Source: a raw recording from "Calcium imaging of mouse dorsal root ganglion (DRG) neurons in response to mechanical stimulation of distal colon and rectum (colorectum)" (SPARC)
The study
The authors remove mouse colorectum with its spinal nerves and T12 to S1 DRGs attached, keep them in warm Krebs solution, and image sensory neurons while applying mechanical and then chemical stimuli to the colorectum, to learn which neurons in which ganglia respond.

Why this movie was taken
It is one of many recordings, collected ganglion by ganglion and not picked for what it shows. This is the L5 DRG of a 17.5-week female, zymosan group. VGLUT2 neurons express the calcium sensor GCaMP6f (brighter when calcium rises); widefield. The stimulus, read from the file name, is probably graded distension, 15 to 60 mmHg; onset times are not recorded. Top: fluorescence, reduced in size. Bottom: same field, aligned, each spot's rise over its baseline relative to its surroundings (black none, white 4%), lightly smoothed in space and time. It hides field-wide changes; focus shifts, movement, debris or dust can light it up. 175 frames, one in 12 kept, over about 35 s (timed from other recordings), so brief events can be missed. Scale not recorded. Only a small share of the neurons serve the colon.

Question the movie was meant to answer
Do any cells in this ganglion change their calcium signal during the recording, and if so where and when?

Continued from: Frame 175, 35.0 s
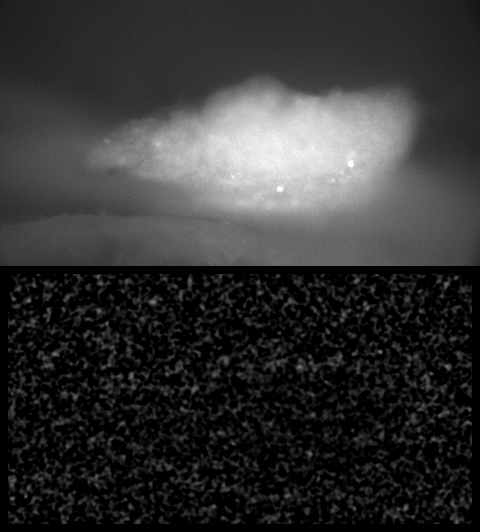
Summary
Colorectal sensory neurons carry stretch-evoked spikes from gut endings to somata in the DRG, where spikes open calcium channels and GCaMP6f reports the calcium rise. The whole preparation was displaced and released four times, at about 5.8 to 10.4, 12.0 to 16.8, 18.5 to 23.4 and 25.0 to 29.9 s, the last two shifts each about double the one before. These are probably the 15, 30, 45 and 60 mmHg steps tugging on the nerves: earlier work used 5-second steps (PMC6513768), another distension recording of this ganglion shifts at the same times, and a shear recording does not. No neuron answered the first two. In the third, a spot at the far end rose from 20.9 s; it dimmed in the pause, recovered in the fourth and faded by about 30.6 s. One neuron in the bulk rose from 22.3 s to about 6% above its surroundings by 23.3 s, stayed bright through the pause, declined slowly, then cleared faster after 30.0 s, with about 1% remaining at 35.0 s. A weak neighbour brightened only in the pause, at 23.7 to 24.9 s. A junction disturbance swapping gain for loss, and spots on the lower margin, were probably movement, focus or shading.

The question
Yes. One cell in the bulk, near the tapered part, very probably changed its calcium. Frames at 16.9 s (absent), 23.3 s (bright), 29.6 s (still present) and 35.0 s (almost gone) show it. It rose while the tissue was held still and kept its place and brightness through both later shifts, so movement does not explain it. The far-end spot is a probable second cell and the brief neighbour a possible third. No other cell changed convincingly, though brief, deep or field-wide responses could be missed. Step times can be inferred, but the link to distension remains unproven: both main signals began two to four seconds into the third step, and the bulk neuron ignored its release and the fourth onset. In the shear recording of this same field, two other spots gave similar multi-second rises, one before the tissue visibly shifted, so spontaneous firing is plausible.

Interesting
1. The far-end spot brightened with the two largest steps and dimmed between them, as a high-threshold afferent might, and all seven L5 colorectal afferents in earlier work were high-threshold (PMC6513768). Movement at the border could also modulate it. Confidence is low. Repeat graded distensions at one depth with a recorded pressure trace and a calcium-insensitive reference label.

2. The weak neighbour brightened over a second after the main neuron. In other work, inflammation strengthens gap-junction-mediated interaction between DRG neurons, involving satellite glia (reviewed in PMC9916822), so activity might have spread; independent firing is at least as likely. Confidence is low. Image at full rate and depth, with and without a gap-junction blocker, in zymosan and control mice.

3. Compact bodies near the lower margin stay bright throughout. They may be damaged, calcium-loaded neurons, strong expressers or autofluorescent material. Confidence that they were not firing in step with the main neuron is moderate; their identity is unknown. Test with high potassium, a viability dye and imaging outside the GCaMP band.

